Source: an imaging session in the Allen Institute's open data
# Seven minutes in which visual cortex lost most of the film but kept firing

Half an hour into this session, a patch of mouse visual cortex largely stopped following the film on the screen. The film kept playing, the mouse kept running at 30 cm/s, and the neurons were on average as active as before. Yet their usual responses shrank to a quarter. Seven minutes later the mouse paused briefly, and the responses came back within seconds.

The cause may have been at the eye, although that is a guess. If so, the episode shows what a cortical circuit does when its detailed input fades. Most cells traded rare large responses for a slightly higher background, and a small group of probable inhibitory cells turned down. Changes in overall brightness still got in, and so did signals about running.

## The circuit and the experiment

Primary visual cortex receives signals from the eye through the thalamus, mainly in layer 4. That layer drives layers 2 and 3 above it, and layer 5 below sends much of the output elsewhere. Most neurons are excitatory and respond selectively. A minority are inhibitory, and many of these respond broadly. Running generally strengthens visual responses. All of this is known from other work.

The mouse was a five-month-old male with a calcium indicator, jGCaMP8s, concentrated in the cell bodies of both excitatory and inhibitory neurons. Eight planes, each 400 µm across and at nominal depths of 40 to 320 µm, were imaged about 11 times a second. They held 2,352 neurons after likely duplicates were removed. Activity is given here in standard deviations (SD) of each cell's own signal.

This was passive viewing, with no task or reward. Over 76 minutes the mouse saw 28 film clips once each, then an 81-second film 20 times, then 27 more clips. It ran for 94% of that time and covered about 1.3 km.

On twelve ordinary showings of the repeated film, picked out afterwards and called the clear repeats below, the cortex behaved as expected. More than 99% of cells followed the film better than chance. A typical cell's activity correlated at 0.32 between two showings. The population identified which of the 81 seconds was on screen 93% of the time on a held-out showing, where chance is about 1%, and 100 randomly chosen cells managed 85%.

## The film response collapses, then returns intact

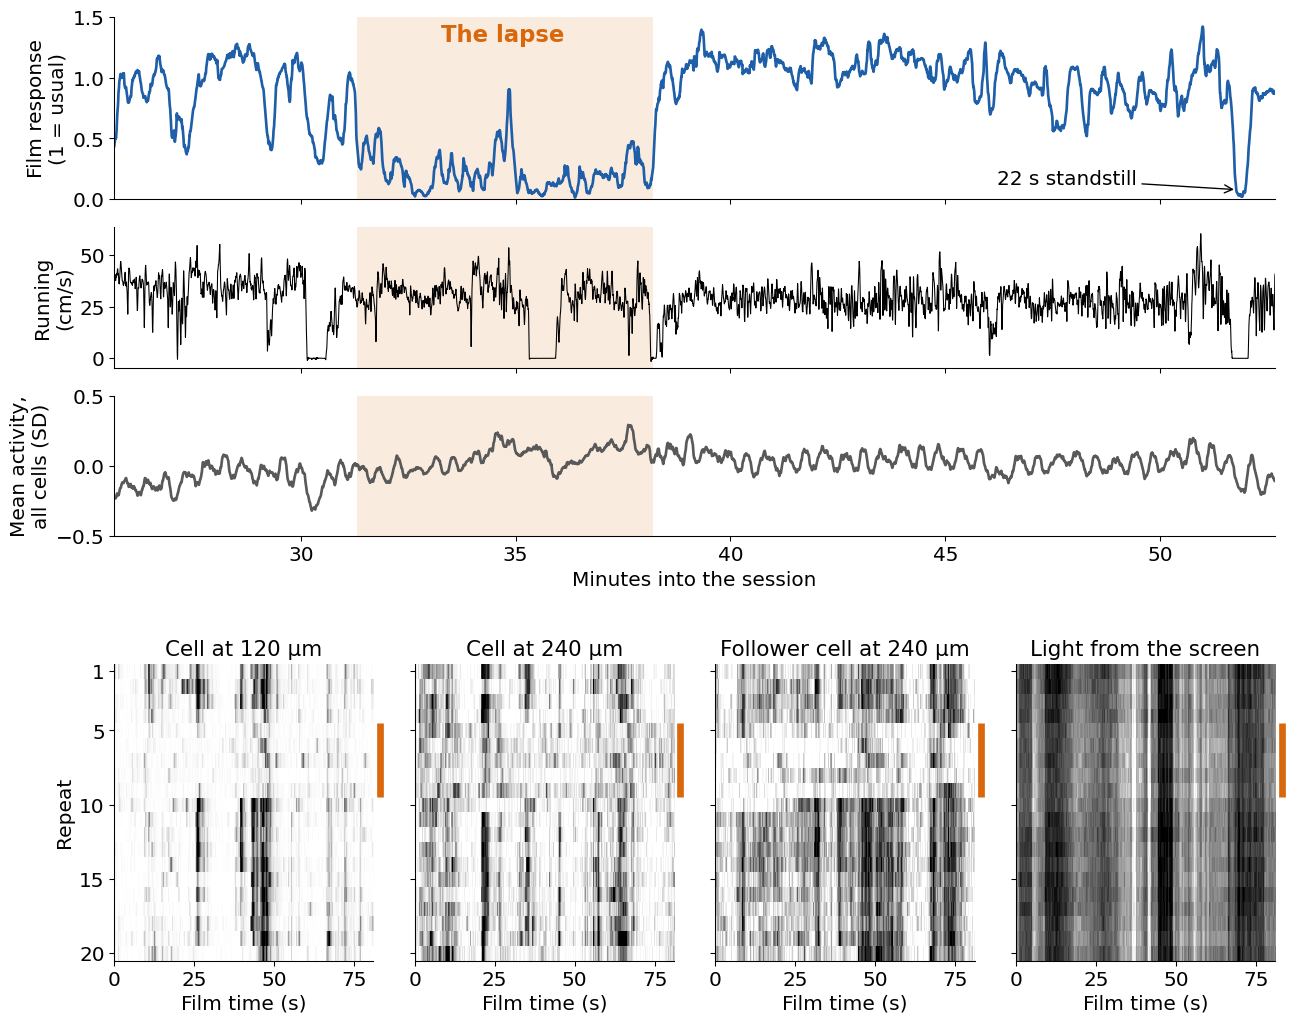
The upper traces follow the 20 repeats. Below them are three especially reliable cells, with darker shades for more activity, and the screen's own light, dark where the film was dark. Orange marks the lapse.

During repeats 5 to 9, the population's usual response pattern fell to 25% of its normal size. The typical cell's correlation between showings dropped to 0.09, and the usual pattern identified the right second only 31% of the time. Of the 1,868 most reliable cells, 91% lost more than half their response. Every depth was affected, keeping 20 to 33%, and so was every part of the imaged field.

The lapse set in over about a minute and ended abruptly. It was broken by a few recoveries of up to four seconds, some nearly complete, while the mouse ran. The response stood at 14% in the ten seconds before a short pause in running, and at 90% in the ten seconds after. The cells then resumed their old preferences. Response patterns from before and after correlated at 0.95, once trial-to-trial noise was allowed for. There was no sign that anything had been relearned or worn out.

The simplest explanations fail. A little screen light reached the microscope, and it traced the same film at the same strength throughout, so the display was working. The remaining responses were on time to within 20 ms. Median running speed was 30 cm/s in both conditions, and the loss held at matched speeds. The imaged planes ended the session within 3 µm of where they began. The diffuse glow between cells, which a small shift of focus would hardly affect, lost its film response just as the cells did.

What remained was more than a faint copy of normal vision. Taken as a whole it was about half the normal size, but it correlated at only 0.50 with the usual pattern, again allowing for noise, and had a consistency of its own. Four other lapse repeats identified the second on screen 46% of the time, whereas four clear repeats managed 28%. The surviving responses favoured sudden changes in overall brightness, as read from the stray light. Just after the film's ten largest brightness jumps, cells kept 57% of their repeatable variation in activity. Far from those jumps they kept 19%.

A translucent veil would do this, passing changes in light level while erasing detail. My best guess is a partly closed lid, or fluid over the eye. The pause that ended the lapse began with small back-and-forth wheel movements, which could have been grooming, although a similar fidgety pause also came less than a minute before the lapse began. A motionless 37-second pause in mid-lapse cured nothing. No view of the eye was available, and a large shift of gaze or an internal change of state remains possible. Arousal is known to alter visual signals as early as the output of the retina (Neuron, 2020, PMC7427318).

## Activity is redistributed, and one small group turns down

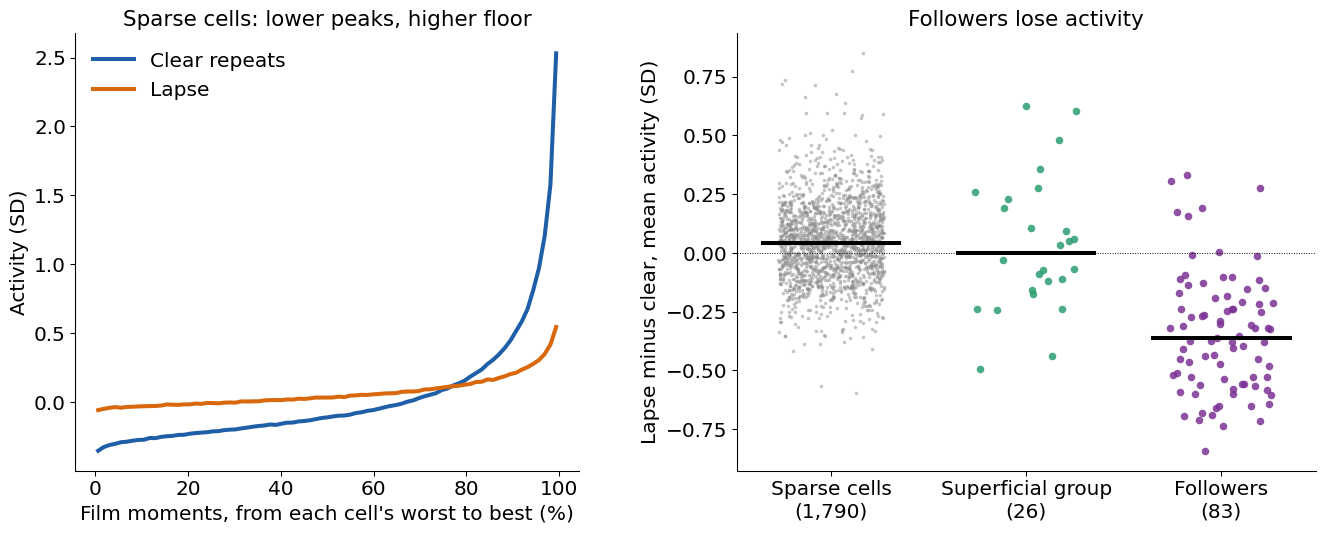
Losing three quarters of the usual film response did not quieten the cortex. Mean fluorescence rose by about 1%, and spiking inferred from it by about 5%.

Most of the population consisted of 1,790 sparse cells, which fire in occasional bursts and are probably mostly excitatory. The left panel ranks the moments of the film by each cell's preference, judged on separate showings. In its best 5% of moments, the average cell fell from 1.57 SD to 0.40 SD. In the worse half of the film it rose, from −0.22 to −0.01 SD. This flattening shows that the cells lost their usual preferences, but the same bursts fired at other moments would produce it too.

The firing itself changed more modestly. Regardless of what was on screen, a sparse cell's median level rose by about 0.1 SD on average, and it rose in four cells out of five. The level reached in its most active 1% of the time fell from 3.4 to 2.6 SD. Large calcium transients became rarer, falling from 2.0 to 1.2 per cell per minute. Clear vision thus appears to hold a cell slightly lower most of the time and drive it harder for a few moments. One possible mechanism is inhibition recruited by the film itself.

A candidate source stood out. During the opening clips, before any lapse, 83 cells (3.5% of the total) were almost continuously active and rose and fell together. I call them followers, because they tracked the summed activity of the sparse cells. In the repeated film a typical follower's average response correlated with that sum at 0.61, against 0.19 for a typical sparse cell. Their fluorescence trailed it by about 40 ms, but their inferred spiking did not, so the name implies no order of firing. Pairs of followers correlated at 0.25, and almost as strongly when more than 200 µm apart. Pairs of sparse cells correlated at less than 0.01.

In the lapse, 76 of the 83 followers lost activity, by a median of 0.36 SD (right panel). The sparse cells' sum did not fall, so the followers probably track visual drive more than local firing as such. Not all continuously active cells behaved this way. A second coordinated group of 26, nearly all in the top 120 µm, split evenly between gains and losses.

The followers resemble parvalbumin interneurons, which are known to be broadly tuned and densely connected with nearby excitatory cells (Neuron, PMC7618320). Some could be somatostatin interneurons, which prefer high contrast, whereas VIP interneurons prefer weak stimuli (eLife, 2020, PMC7591255). The superficial group might contain VIP cells and layer 1 interneurons. These identities are guesses from activity and depth alone.

A plausible account is that weaker input recruits less inhibition, which frees background firing. It is at best incomplete. Quiet scenes in the clear film lowered the followers even more than the lapse did, yet the sparse cells fell slightly too. Sparse-cell activity also climbed through the lapse, from −0.03 SD in its first repeat to 0.14 SD in its last. That could be recovery from adaptation or simply slow drift, since it had already risen by 0.11 SD over the first three clear repeats.

## With little to see, cells keep their partners

The session had almost no time without a film, only about seven seconds of blank screen at each end. The opening blank is nonetheless suggestive. Cells that were more active then than in the first film tended to be those that gained in the lapse, and cells that were less active tended to lose. The two patterns correlated at 0.42, higher than for any of 143 comparison stretches of film, or at 0.33 when the blank was set against all the opening clips. The lapse also resembled two quiet, steadily lit scenes of the clear film, at 0.56. The circuit seems to settle toward a similar arrangement whenever it has little to look at.

The background activity in the lapse was organised. Take the 1% of sparse-cell pairs that were most alike during the opening clips, counting only cells more than 50 µm apart. During the lapse, their fluctuations around the average film response still correlated at 0.12, roughly ten times the value for pairs in general. The same pairs also fluctuated together in clear repeats, at 0.10.

Cells that respond together therefore also vary together when the film drives them only weakly. Shared inputs or mutual connections would explain this. Some vision remained, however, so the lapse is only an approximation to spontaneous activity.

## The lapse probably returned for the last twenty minutes

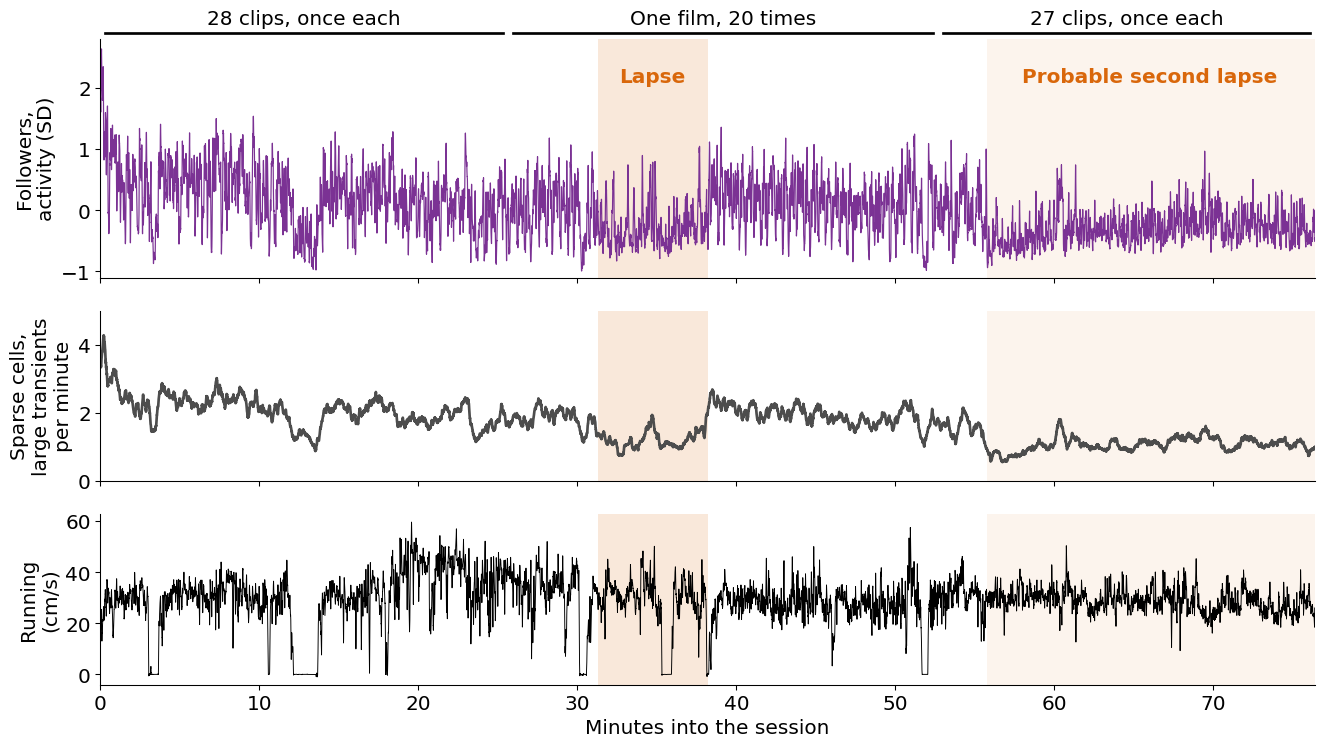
At about minute 56, partway through a clip, the followers dropped again. Apart from a short revival near minute 60, they stayed low to the end. Their fluctuations within a clip shrank from a median of 0.50 SD in the opening block to 0.29 SD. Twenty of the last 23 clips moved them less than any of the first 28. Large transients in sparse cells halved, from 2.1 to 1.1 per minute, while mean fluorescence stayed within 1% of its early level.

Broadly the same cells gained and lost as in the first lapse: the two patterns of change correlated at 0.50. The way individual cells responded to brightness changes also matched the lapse (about 0.7) better than the clear repeats (about 0.5), which was not true during the opening clips. The mouse ran without a real stop through this whole period, which fits the guess that it took a pause to clear the eye for long.

This evidence is weaker than for the first episode. The late clips were shown only once, and the followers had also been declining slowly across the session. The late clips did contain as many brightness changes as the early ones, about eight a minute, but their fine detail is unknown. If the reading is right, this steadily running animal spent over a third of the session with degraded vision.

## A narrow band responds first, and the cells below can be briefly suppressed

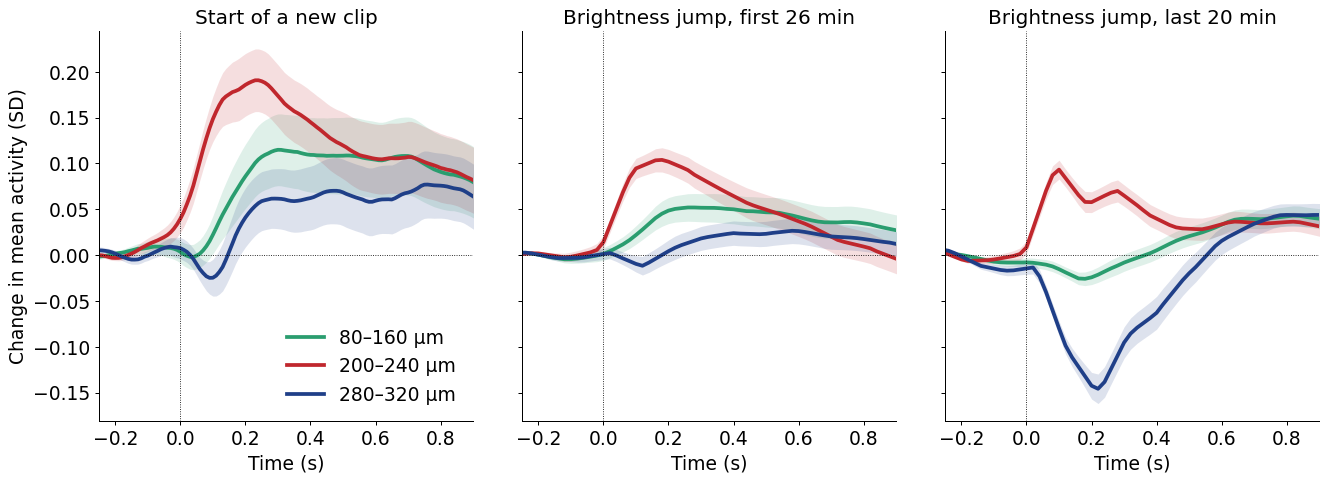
Cells at 200 to 240 µm led the response to a new clip (left panel; shading shows standard errors). They reached half their peak at about 60 ms. Cells at 80 to 160 µm took about 160 ms, and those at 280 to 320 µm took 180 to 200 ms. The lead over the upper cells was 100 ms, with a 95% interval of 55 to 160 ms, and the middle band was ahead at 28 of the 31 clip starts before minute 56. It held between planes scanned at the same instant. These are averages of calcium signals sampled every 93 ms, and do not measure synaptic delays. In inferred spiking the lead was about 50 ms, and during continuous film it was only 20 to 30 ms.

This band may be the thalamic input layer, although it lies shallower than layer 4 is usually placed. Cell bodies were smallest at 240 µm, with a cross-section of 133 µm², and much larger at 320 µm, at 187 µm². That would fit layer 4 giving way to layer 5. But cells at 280 µm were almost as small, at 136 µm², and responded late, so size and timing do not mark quite the same boundary.

The late period seemed to separate the entry of a signal from its spread. Across 188 brightness jumps in the opening clips and 174 of similar size in the last twenty minutes, the middle band's first response was about the same, at 0.086 and 0.084 SD. What followed was very different. Early in the session the upper cells were excited next, and the deep cells barely changed on average. Late in the session the upper cells dipped slightly and the deep cells dropped by 0.12 SD, with 82% of them going down. The drop was deepest at about 0.2 seconds and was over by 0.6 seconds. It followed both brightening and dimming, so stray screen light cannot explain it.

The preserved first response argues against a general shutdown of input from the thalamus. A possible mechanism for the rest is that a change in light level recruits fast inhibition, which is normally offset by excitation from the new picture's detail. Without the detail, inhibition would dominate. One result cautions against tying this to the lapse alone. The ten jumps in the repeated film suppressed deep cells equally in clear and lapse repeats, by 0.06 SD. The suppression survives the lapse, but some scenes evoke it in normal vision too.

## Signals about running survive the lapse

During running, 80 of the 83 followers and all 26 cells of the superficial group were more active than in nearby pauses, by about 0.7 SD. The typical sparse cell gained only 0.08 SD. This fits reports that running excites several classes of interneuron during visual stimulation (eLife, 2016, PMC5030095). Much of the followers' gain may be visual, however, because stopping also weakened the film response. Around the one long pause inside the lapse, running raised them by only about 0.3 SD, against 0.7 to 1.0 SD around the other long pauses.

The population also tracked second-to-second changes in pace, and this signal largely survived the lapse. Speed estimated from the cells matched real speed, on held-out data, at 0.74 in clear repeats and 0.71 in the lapse, although movement of the brain may contribute to both. The cortex seemed still well informed about the body while poorly informed about the screen, as expected if the two signals arrive by separate pathways.

The cells kept pace with the movement. Their fluorescence best matched the speed of 0.2 seconds earlier, but their inferred spiking matched the present speed, so the delay probably belongs to the calcium signal. Followers rose in the second before four of the eight restarts from rest, too few to say whether they anticipate running.

Stopping could have a drastic effect of its own. In the one motionless pause outside the lapse during the repeated film, lasting 22 seconds, the film response fell to 7% of normal. It recovered when running resumed. In the earlier, fidgety pause it held at 38%. The near-total loss seems too large for the usual effect of running on response strength, and may mean that this mouse narrowed or moved its eye when it rested.

All of this comes from one mouse on one day, and the central event happened once for certain. It does show that neither brisk running nor a normal level of activity guarantees that visual cortex is representing the scene in its usual way. Here the better signs were rare, large responses in the many sparse cells and strong activity in the few followers.

